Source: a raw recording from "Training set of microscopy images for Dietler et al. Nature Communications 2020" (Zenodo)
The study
The authors gathered phase-contrast images of live budding yeast (Saccharomyces cerevisiae, W303 background) to train YeaZ, a neural network that outlines yeast cells. The collection mixes normally growing cells, cell-cycle-arrested mutants and DNA-damaged cells, in glucose, galactose or raffinose.

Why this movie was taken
It is one of many training recordings, not a designed comparison, and has no designated control. Its genotype, sugar, treatment and any stimulus times are not recorded. Per the paper's general methods, cells grew in a CellASIC microfluidic chip in synthetic complete medium and were imaged with a 60x objective. There is one greyscale channel, phase contrast, with no fluorescent marker; bright rims around cells are optical halos. The field is a crop of a larger image, at about 0.108 µm per pixel (inferred), so roughly 67 by 51 µm. There are 5 frames, in stored order inferred to be time order; the interval, its evenness, and the start and end times are unknown, so rates cannot be measured. Contrast is fixed across frames, and frames were not registered, so whole-field shifts may remain.

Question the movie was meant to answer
No biological question is recorded; what, if anything, changes in the number, size, shape, position and internal appearance of the cells across the five frames?

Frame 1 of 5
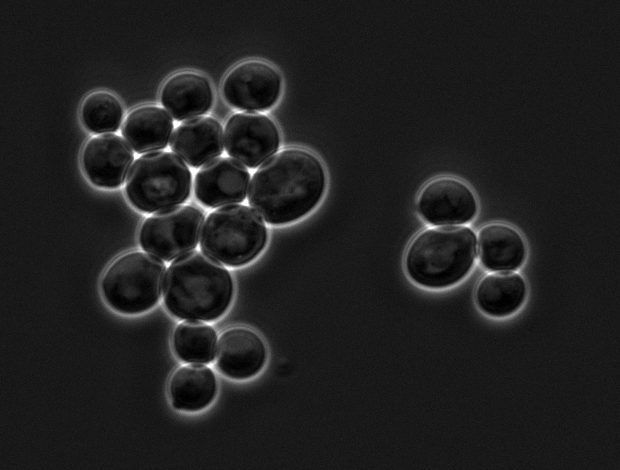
Budding yeast grow here as two separate microcolonies, one of about 17 cells and one of four, probably each descended from one or a few founders whose daughters stayed beside them. Normally a yeast cell enlarges through G1, commits to division, and directs secretion of membrane and wall material to one site. A bud grows there, receives a nucleus, and is cut off by a septum. The daughter starts smaller than its mother and must grow before it buds.

The movie can show whether these cells are growing, budding or stalled; genotype, sugar and treatment are unknown.

The cells look intact: their dense cytoplasm stays dark in phase contrast, and none has the pale, collapsed look of a lysed cell. Paler areas inside are probably vacuoles, whose watery contents are less refractile; one mid-colony cell has a single round one, while others have irregular or fragmented-looking interiors. Diameters run from roughly 4.5 to 8 µm, and the largest cells could be older mothers, diploids or cells delayed in division while still growing. Crowded cells flatten against their neighbours. Almost every cell looks unbudded, so most are probably in G1. Two show a possible emerging bud: the lowest cell has a tiny dark point at its edge, and the upper cell of the foursome has a small dark notch on its free side. Still contacts cannot separate attached buds from finished daughters.

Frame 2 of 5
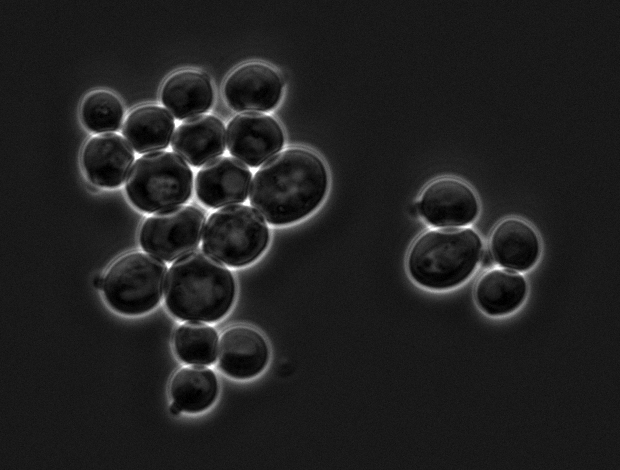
Several cells have passed the commitment point late in G1 and are now budding, so the microcolonies are alive and cycling rather than stalled. The dark point on the lowest cell has become a distinct knob about 1 µm wide, and the notch on the upper cell of the foursome has also grown into a knob, confirming both as buds. A new knob projects from the outer side of a large cell in the main colony. Fainter bumps on three other edge cells are possible buds. Size does not set the order: one of the smallest cells is among the first to bud, while the largest cell in the colony shows no bud.

In the foursome, the largest cell has a small dark outgrowth facing its right-hand neighbour, which has shifted about 1.5 µm and pivoted around the cell below. The bud probably pushed it, so those two were touching cells, not mother and attached bud.

Mother cells barely enlarged, as expected when polarity (Cdc42, actin cables) directs secretion into the bud and turgor expands its soft wall. So many buds at once, in cells that were nearly all unbudded, suggests partial synchrony, perhaps after release from an arrest, though chance or a long interval could also explain it.

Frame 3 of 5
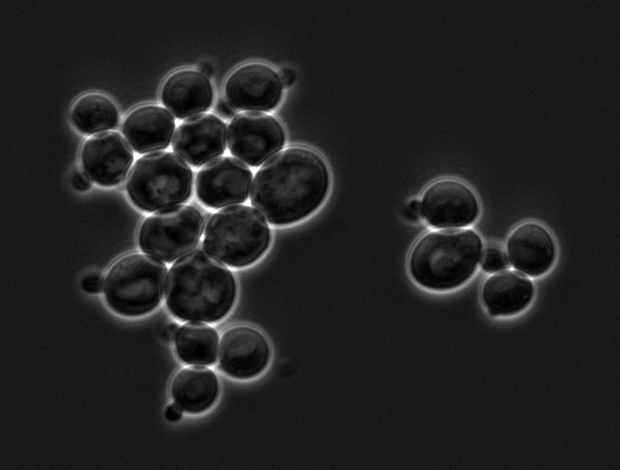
The budding cells are now putting most of their visible growth into their buds. The knobs on the large edge cell and the lowest cell have widened to about 2 µm while their mothers hardly changed. The three doubtful bumps on edge cells are now clear buds, and a dark body between the two top cells and a faint one beside the small lower cell may be others. Their similar sizes strengthen the case for partial synchrony, without revealing its cause.

In the foursome, the largest cell's bud has swollen to nearly 3 µm and wedged against both neighbours, moving the farther one another 1.5 µm or so. This supports turgor-driven bud expansion as the push. The upper cell's bud looks double, perhaps because it is tilted out of focus. A small notch on the lower cell may be a bud just starting.

Budding is probably beginning inside the crowded colony too: a dark spot has appeared at the top of the large lower-colony cell, where it meets the mid-colony pair above. Several other large cells still show no bud, but crowding could hide one. That largest foursome cell's irregular pale interior now looks like one rounder vacuole, possibly through fusion, although a focus change could mimic this. No bud has visibly separated.

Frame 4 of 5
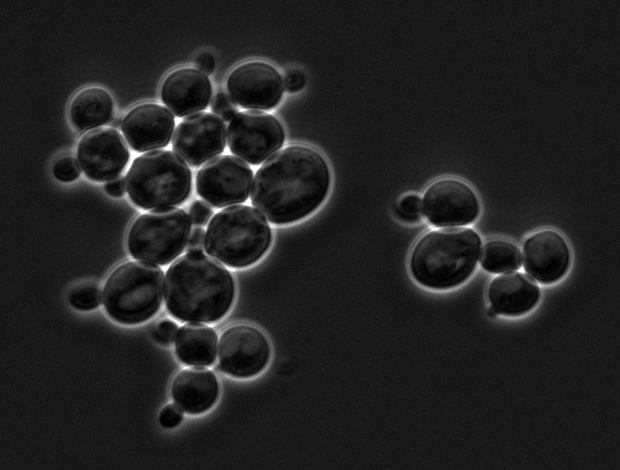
More cells have now budded, some inside the crowded colony. Three small dark bodies, probably buds, fill the place where two large mid-colony cells met; the lowest lies where a dark spot first marked the large cell below, so the lower two may be one bud of that cell. They have opened a gap of about 1.5 µm, so turgor-driven bud growth is probably prying the neighbours apart. A second small body has also joined the one between the top cells. Another new bud lies between the large left-hand cell and a neighbour that already has a bud, so the large cell is its likelier mother. That budded neighbour is rolling, its bud having swung about 40 degrees around the colony edge since it first showed.

Earlier buds keep enlarging while their mothers barely change. The lower-left one has lengthened to about 3 µm, as expected if secretion still favours the tip. In the foursome, the largest cell's bud is now about 4 µm long, pushing the farther cell another 2 µm or so, and the notch on the lower cell has become a tiny bud. This spread of bud sizes means that any synchrony is loose.

The largest foursome cell's vacuole looks irregular again, weakening the fusion idea. No bud has clearly separated.

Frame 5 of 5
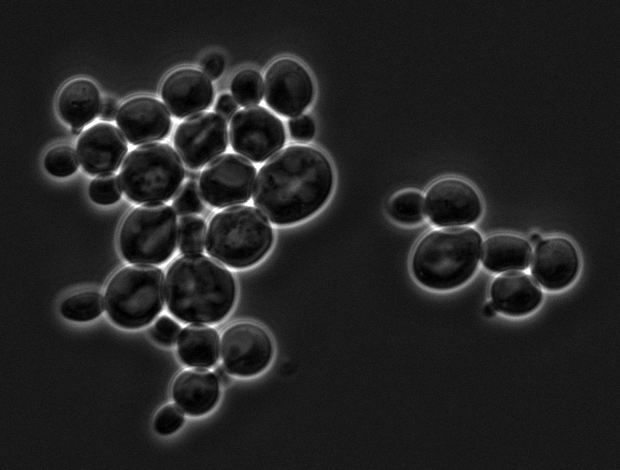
Most cells are now committed to a cycle, with roughly 18 buds among the original 21 cells, and bud growth is remodelling the colony. Between the top cells, a bud has swollen to about 3.5 µm and probably pushed the upper-right cell about 3.5 µm outward. That cell rolled nearly a quarter turn, carrying its own bud with it, so this pair is still joined.

In the mid-colony gap, buds have widened to about 3 µm and are moulded by their neighbours, showing that soft young walls yield to crowding. The lower two bodies there now read as one bud on the large cell below.

All four cells of the foursome now carry buds: the right-hand cell has just started one, while the largest cell's bud reaches about 5 µm. The seven earliest mothers have stayed within about 5% of their starting outline area across the movie. Several cells that budded late or show no clear bud, including the upper-left edge cell, the foursome's right-hand cell and the largest cell, gained roughly 10 to 20%. This fits the known pattern that the cell body grows in G1 and the bud takes over afterwards (PMC10371227). Vacuole shapes vary without a trend, and no bud visibly separates, so completed division remains unshown.

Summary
A budding yeast cell grows in G1, commits to division, then polarises secretion to one site, where turgor expands a soft-walled bud. Here 21 mostly unbudded cells in two microcolonies entered this phase. In frame 1 two cells showed a dark point or notch, which frame 2 revealed as buds, along with other small buds. By frame 3 the early buds were about 2 µm wide while their mothers had barely enlarged, and the first signs of budding appeared inside the colony. More followed in frame 4, and frame 5 showed roughly 18 buds.

The bud on the foursome's largest cell reached about 5 µm and probably pushed its neighbour away in steps. In frame 5 another swelling bud probably displaced the upper-right cell, which rolled with its own bud still attached. Bud onsets were spread over the frames, so this is a loose wave of budding rather than tight synchrony. Two companion crops under the same recording name also begin almost unbudded and then bud over their five frames, so the wave is not a chance feature of this field. The apparent vacuole fusion was not sustained. No division was seen to finish, and real rates are unknown.

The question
The movie answers the question clearly for budding and partly for the rest. The original 21 cells all remain, and visible buds rise from two possible buds in frame 1 to about 18 in frame 5, though hidden contacts make this count approximate. The earliest mothers keep their outline area within about 5%, while several late-budding or unbudded cells gain roughly 10 to 20%; buds grow from about 1 µm to as much as 5 µm (frames 2–5). Buds lengthen or become moulded by neighbours, and cells shift, pivot or roll, most clearly in frames 2–5 of the foursome, at the left edge from frame 3, and in frame 5 of the upper-right cell. Vacuole-like areas vary without a trend, and focus may contribute. Completed division, genotype effects and responses to sugar or treatment cannot be judged.

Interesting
1. Almost all cells begin unbudded, several are large, and many then bud within a few frames, here and in the companion crops. They may be recovering from a G1 delay or arrest that allowed continued growth; in other work, cells blocked from budding keep enlarging and bud once released (PMC6303054). Small cells were among the first to bud and the largest showed no bud, so size did not set the order. I am fairly confident of the pattern but not of its cause. Recorded treatment times and a Whi5 reporter, whose stable nuclear exit accompanies commitment and budding (PMC2797597), would test this.

2. Early buds formed mostly on free edges, with interior signs from frame 3 and more from frame 4. Pressure from confined growth is known to inhibit yeast growth and division (PMC11809470), so crowding might delay budding. My confidence is low: these colonies have free space to spread, a loose group of five in a companion crop budded no earlier than its more crowded neighbours, and crowding also hides small buds. Z-stacks with a septin marker, comparing loose and confined colonies, would separate these.

3. The largest cell, at the main colony's right edge, shows no identifiable bud in any frame, yet its outline area grows by roughly 8 to 15%. It is therefore probably still growing in G1 rather than inert, and may be old, differ in ploidy or be delayed in its cycle. My confidence is low to moderate, since a bud could lie above, below or between neighbours. Bud-scar staining, DNA content and longer tracking would distinguish these.

